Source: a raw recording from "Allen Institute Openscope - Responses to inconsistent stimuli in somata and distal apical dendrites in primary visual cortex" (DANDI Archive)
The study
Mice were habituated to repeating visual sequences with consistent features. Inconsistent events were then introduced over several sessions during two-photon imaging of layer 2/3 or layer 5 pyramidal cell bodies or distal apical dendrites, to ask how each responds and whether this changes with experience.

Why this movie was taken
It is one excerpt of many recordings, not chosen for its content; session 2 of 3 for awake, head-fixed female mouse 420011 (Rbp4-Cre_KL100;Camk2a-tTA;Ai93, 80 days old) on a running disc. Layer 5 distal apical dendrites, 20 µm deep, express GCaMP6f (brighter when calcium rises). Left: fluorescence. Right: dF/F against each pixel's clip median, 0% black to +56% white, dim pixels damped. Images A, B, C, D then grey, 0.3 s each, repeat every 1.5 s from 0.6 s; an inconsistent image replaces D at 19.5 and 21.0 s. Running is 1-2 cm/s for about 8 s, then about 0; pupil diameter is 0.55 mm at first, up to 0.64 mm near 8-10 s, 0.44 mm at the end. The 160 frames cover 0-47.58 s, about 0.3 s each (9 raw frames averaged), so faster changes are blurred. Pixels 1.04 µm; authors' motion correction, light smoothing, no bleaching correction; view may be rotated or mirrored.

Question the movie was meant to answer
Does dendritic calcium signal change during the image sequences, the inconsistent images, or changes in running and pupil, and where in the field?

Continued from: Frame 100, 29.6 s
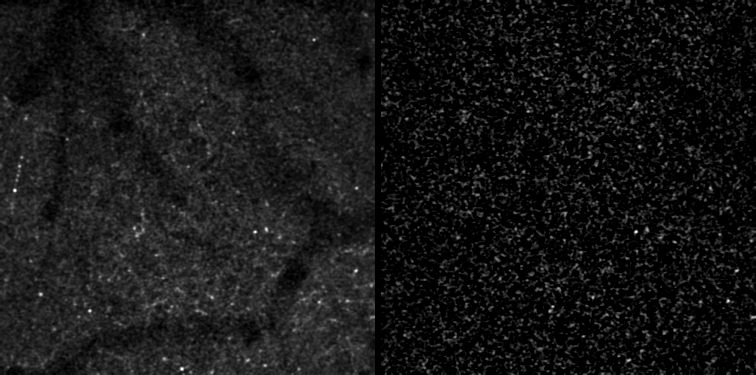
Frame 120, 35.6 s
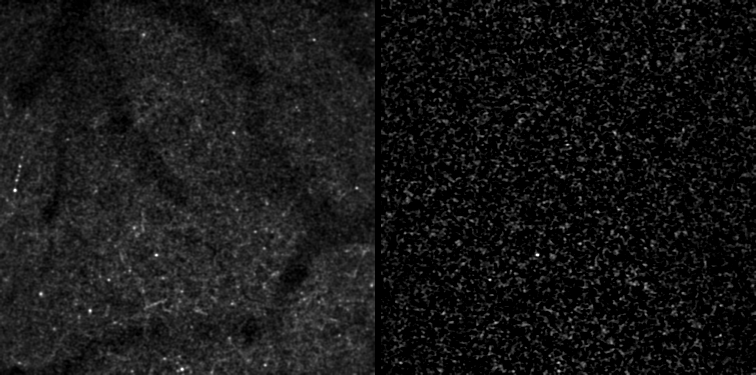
The tuft remains in its quiet state through four more familiar cycles, with modest signals at places that were active earlier. At 31.4 s, in C, the thin oblique process of the upper field, last seen at 15.9 s, shows faintly again, and beaded spots toward the upper-right edge brighten. Several spots in the lower middle field stand out at 31.4-31.7 s, but a fine branch sharpens beside them, so many probably moved into focus; one of them was already bright at 30.2 s.

At 32.6 s, as B plays, a thin process roughly 40 µm long rises left of the right-hand vessel, ending in a bright spot at the place that was active at 18.0 and 25.4 s. It dips at 32.9 s, returns at 33.2 s, and by 33.5 s, in grey, only the spot and a short stub remain; little is left at 33.8 s. This pattern suggests repeated short calcium entry in one branch and its spot, though small focal changes could also hide the thin process.

The next D sampled, at 34.7 s, brings no such group. A new isolated spot at 35.6 s is also bright in raw fluorescence. With the mouse still, nothing here suggests shared recruitment by the images or a delayed effect of the inconsistent ones.

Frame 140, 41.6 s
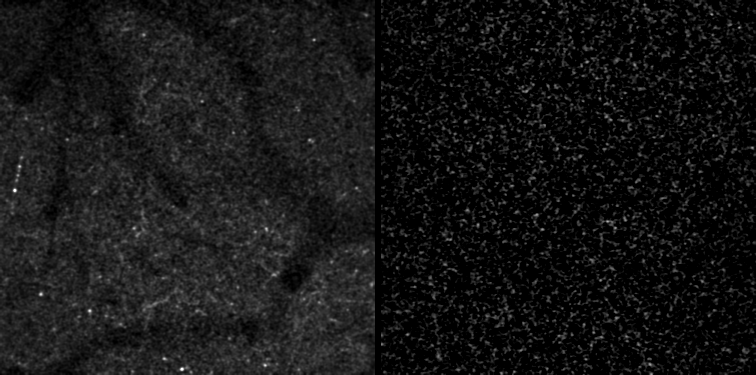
The tuft stays quiet through four more familiar cycles, with two brief local signals. At 37.1 s, as B plays, the short process left of the right-hand vessel lights once more. At 39.2 s, in grey, a row of spots some 40 µm long lights up near the upper-right edge and is still bright at 39.5 s, as A returns, when separate spots also brighten above the right-hand vessel shadow and near the right edge. The row was not prominent at 38.6 s, and all have faded by 40.7 s. It lies where beaded spots showed at about 26.5 and 31-33 s, so it may be one short stretch of beaded dendrite or axon with recurring calcium entry. The scattered spots could be separate inputs, but no bright branch links them, so a shared tuft spike is not supported. The same point in the cycle at 36.5 s shows no such row, so the images do not explain it.

The isolated spot of 35.6 s is gone by 36.5 s. Another beside the lower-right vessel shadow recurs in raw fluorescence, then drops out by 41.6 s as that shadow becomes rounder, so it probably left focus. Neither D sampled (37.7 and 40.7 s) recruits a shared response.

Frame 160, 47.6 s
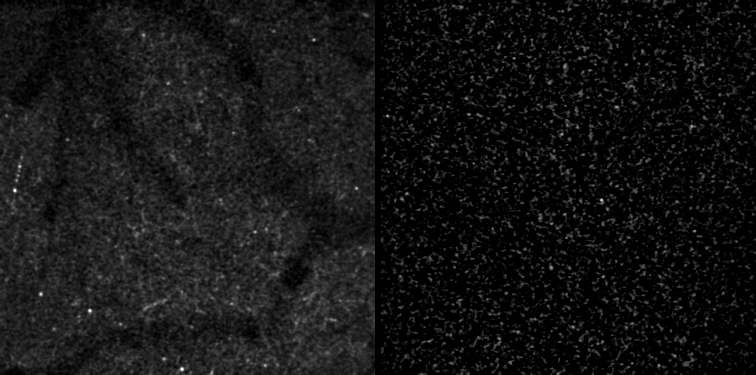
The tuft ends the clip in its quiet state, with activity confined mainly to one small group of sources left of the right-hand vessel, the same place that lit at 18.0, 25.4, 32.6 and 37.1 s. It rises at 42.5 s, in grey, is brighter through 42.8-43.1 s, and is nearly gone by 43.7 s. The group is strongest at 44.6 s, during B, then shrinks, partly returns at 46.7 s, during D, and is almost lost by 47.6 s. This could be repeated calcium entry in one short branch and its spines, or in neighbouring boutons. The group tends to be stronger when the lower-right vessel shadow is elongated, so axial movement probably causes part of the alternation. It has now lit during different images and in grey, and the B sampled at 47.6 s does not reproduce the signal seen at 44.6 s, so no one image explains it.

Across the clip, neither familiar nor replaced images recruit a consistent tuft-wide response. Overall fluorescence instead follows the pupil: it is highest while the mouse walks and just after, drops by about 7% within a second as the pupil narrows, and is lowest now. Both multi-branch events fell in that early, aroused period, but two events only hint that arousal favours them.

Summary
Layer 5 pyramidal neurons spread their apical tufts through layer 1, where feedback and neuromodulatory inputs arrive. In other work, synaptic input, local dendritic spikes and back-propagating action potentials raise tuft calcium, which GCaMP6f reports. Here most tuft branches stayed quiet, broken by brief, sparse signals.

Two larger events recruited several segments. A curved branch about 70 µm long lit with a fork at the left edge and spots in the upper right at 2.1-2.4 s; segments spanning about 100 µm beside the right-hand vessel rose together at 8.7-9.0 s. Both fell by about 70-85% in the next 0.3 s, close to GCaMP6f decay (PMC4177405). Both suggest regenerative spikes or back-propagation, but neither mechanism was measured. Smaller branch events occurred throughout, for example at 1.5, 3.0-3.6, 5.1, 12.3-12.6, 18.0, 21.2, 23.3-23.6 and 25.4 s, several at places active before. Frames with closely similar focus left the main branches dark, so those events are probably calcium; some single spots and fine segments did come and go with focus.

The mesh as a whole was brightest during and just after walking, then dimmed about 7% from 12.3 to 13.2 s as the pupil narrowed.

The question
Partly answered. Images: branch events follow no image reliably. Fluorescence over the field ripples by about 0.7% at the sequence period, highest around D and grey, but vessel shadows ripple nearly as much, so stray screen light or diffuse signal could explain it.

Inconsistent images: no prompt field-wide response. One spot beside the right-hand vessel accompanied the first; a short segment near the upper edge began with the second and peaked at 21.2 s, resembling events during familiar sequences. The mesh rose about 7% by 22.4 s, with slight pupil widening. Two replacements cannot settle this.

Running and pupil: the clearest link. Across 2 s averages, field fluorescence follows pupil size (r = 0.94; 0.77 after removing the trend), and in this mouse's previous session it rose about 10% with walking and pupil dilation. The drop at 12.3-13.2 s is too fast for bleaching. It affected bright and dim tissue, so unresolved dendritic calcium, focus and blood absorption are not separable. Both multi-branch events fell in the aroused period, only a hint.

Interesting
1. The same stretch near the upper edge lit at 0.3, 1.5, 3.0-3.3, 12.3-12.6, 15.3 and 27.5 s, each onset in D or the following grey, yet most Ds passed without it. It may receive input tied to the sequence's end and gated by state. Confidence is low: six events, noticed afterwards. Many more cycles, with image order shuffled, would test it.

2. Single stretches often light while the mesh stays dark. In V1 layer 5 tufts, only about 3% of transients were branch-specific (PMC6974354), so these may be visible parts of wider events. I am confident that the signals are sparse, not that they are independent. Fast volumetric imaging of sparsely labelled tufts with their somata would test this.

3. Two places near the right-hand vessel, about 80 µm apart, were active repeatedly: one mainly at 6.3-12.3 s, the other from 17.7 to 46.7 s. They could be branches driven in different states, or structures that easily cross the plane. A static second-colour marker would separate these.

